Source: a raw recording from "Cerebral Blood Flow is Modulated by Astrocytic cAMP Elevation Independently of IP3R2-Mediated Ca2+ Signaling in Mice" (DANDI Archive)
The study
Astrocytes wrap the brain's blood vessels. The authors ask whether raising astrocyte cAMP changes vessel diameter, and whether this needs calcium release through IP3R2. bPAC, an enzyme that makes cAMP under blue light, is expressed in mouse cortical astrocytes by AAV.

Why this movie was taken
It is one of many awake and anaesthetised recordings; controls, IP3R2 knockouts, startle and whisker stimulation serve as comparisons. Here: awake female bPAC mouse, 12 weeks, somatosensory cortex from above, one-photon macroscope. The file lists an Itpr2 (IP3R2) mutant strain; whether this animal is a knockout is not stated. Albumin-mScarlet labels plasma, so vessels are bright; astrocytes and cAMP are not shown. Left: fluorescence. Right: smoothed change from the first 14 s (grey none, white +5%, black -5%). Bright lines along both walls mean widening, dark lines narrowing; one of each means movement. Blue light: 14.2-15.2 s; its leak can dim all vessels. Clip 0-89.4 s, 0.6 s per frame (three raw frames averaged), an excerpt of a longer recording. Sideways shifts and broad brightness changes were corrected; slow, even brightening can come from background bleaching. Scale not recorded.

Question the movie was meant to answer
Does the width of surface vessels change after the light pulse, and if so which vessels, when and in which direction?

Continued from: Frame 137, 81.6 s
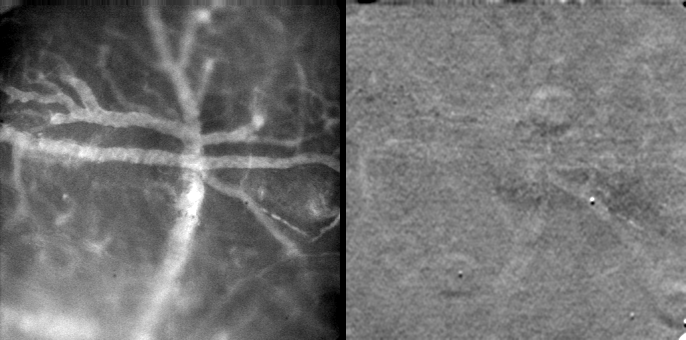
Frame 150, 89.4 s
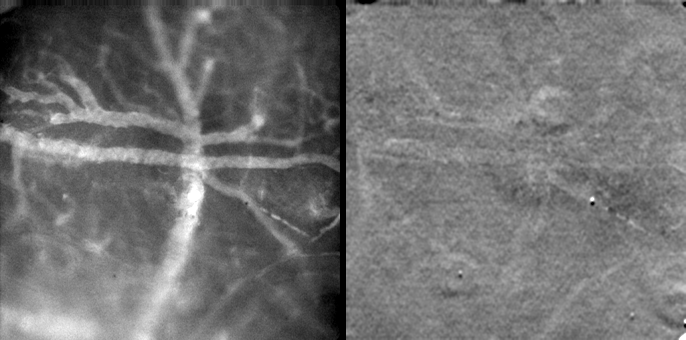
The probable arteries end the clip still cycling around resting tone, about 75 s after the light began. At 82.2-82.8 s the crossing vessel and proximal oblique branch widen by about 4-5%. By 84.0 s dark lines replace this, with narrowing of about 3-4% that lasts to 86.4 s and recedes by 87.0 s. At 88.2 s dark lines return, paired before the trunk, so smooth muscle probably contracts again. By 89.4 s it has relaxed, and both arteries are slightly brighter.

The trunk is brightest at 83.4-84.0 s, after the dilation, and brightens again at 88.2 s, after the smaller relaxation at 87.0-87.6 s. Both fit delayed venous filling, with the arteries already narrowing as it arrives; movement or arousal acting on both vessel types could do the same, and focus could add. A fine vessel far from the crossing brightens from about 87 s and holds, perhaps with more plasma or a small shift.

Similar swings preceded the light, so vasomotion or arousal remains likelier than a sustained bPAC effect. One recording with unstated genotype cannot exclude a small one or test IP3R2.

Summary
Smooth muscle sets arterial calibre by holding partial tone, while veins follow pressure and volume more passively. Here the probable arteries (the crossing vessel and oblique branch) never settled: they swung together by about 3-7% every few seconds before and after the light. Before it they widened by about 5% at 10.8 s and narrowed by about 7% at 12.6 s, and they were still narrowed when the light arrived. During the 14.2-15.2 s pulse they widened briefly (about 4-5% at 15.0 s), then constricted at 16.2-16.8 s and mostly released by 17.4 s. A modest dilation came at 18.6-19.8 s. The largest built from about 25 s to 12-13% at 28.8 s and was gone by 30.6 s. Broader dilations recurred at 48.0 s (5-6%) and 75.0 s (about 9%), with many constrictions between. By 89.4 s calibre was near baseline.

The probable vein trunk dimmed during the light, most likely from leak. Its brightness rose about a second after arterial widening in most cycles, and past the crossing it widened by about 4-6% at 29.4-30.0 s. Vasomotion or arousal acting on arterial muscle is my likeliest explanation; astrocytes, cAMP and behaviour are not shown.

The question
Partly. Surface width does change after the light, mainly in the probable arteries and in both directions: brief narrowing at 16.2-16.8 s, modest widening at 18.6-19.8 s, clear widening at 25-29.4 s, then further swings. The trunk shows one small, delayed widening, after the largest arterial dilation.

The movie does not show that light caused these changes. A similar constriction and brief widening preceded it, and no later arterial change was sustained. The 28.8 s dilation exceeded any pre-pulse widening, but a recording from a control mouse shows arteries widening by 6-9% within about 1.5 s of light onset and by about 10-12% near 28, 46 and 65 s, so neither a quick response nor a delayed dilation of this size requires bPAC. In neurons, the cAMP signal from a brief bPAC flash peaks near 1 s and halves in about 10 s (PMC8522238); if astrocytes are similar, cAMP would already be falling at 28 s, though downstream effects could be slower. With one trial and genotype unstated, neither a small or delayed bPAC effect nor IP3R2 dependence can be judged.

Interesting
1. Arterial width cycles with a typical interval of about 3.6 s, faster than the roughly 0.1 Hz usually called vasomotion (PMC12096159), and larger dilations recur 19-27 s apart (28.8, 48.0, 75.0 s). The fast cycle is secure; the slow one rests on three events. Spontaneous arteriole fluctuations can persist when local neurons are silenced (PMC7556878), so muscle-intrinsic and arousal-driven cycles are both possible. Pupil, movement and noradrenaline-sensor recording, then adrenergic blockade, would separate them.

2. The trunk brightens 1.2 s after arterial peaks in 19 of 21 cycles and dims 1.2 s after arterial troughs in 19 of 21. This links its brightening during constrictions (71.4, 88.2 s) to the relaxation just before, and suggests passive filling. A shared pressure or movement rhythm could give the same lag. Two-photon cross-sections with flow velocity and movement tracking would tell.

3. A fine vessel near the oblique branch's end darkens at 21-25 s and 76.8-80 s, clearing first near the branch and last at its far end. A passing column of red cells that displaces plasma fits better than local narrowing. Confidence is moderate, with two events. Fast line scans with labelled red cells would test it.

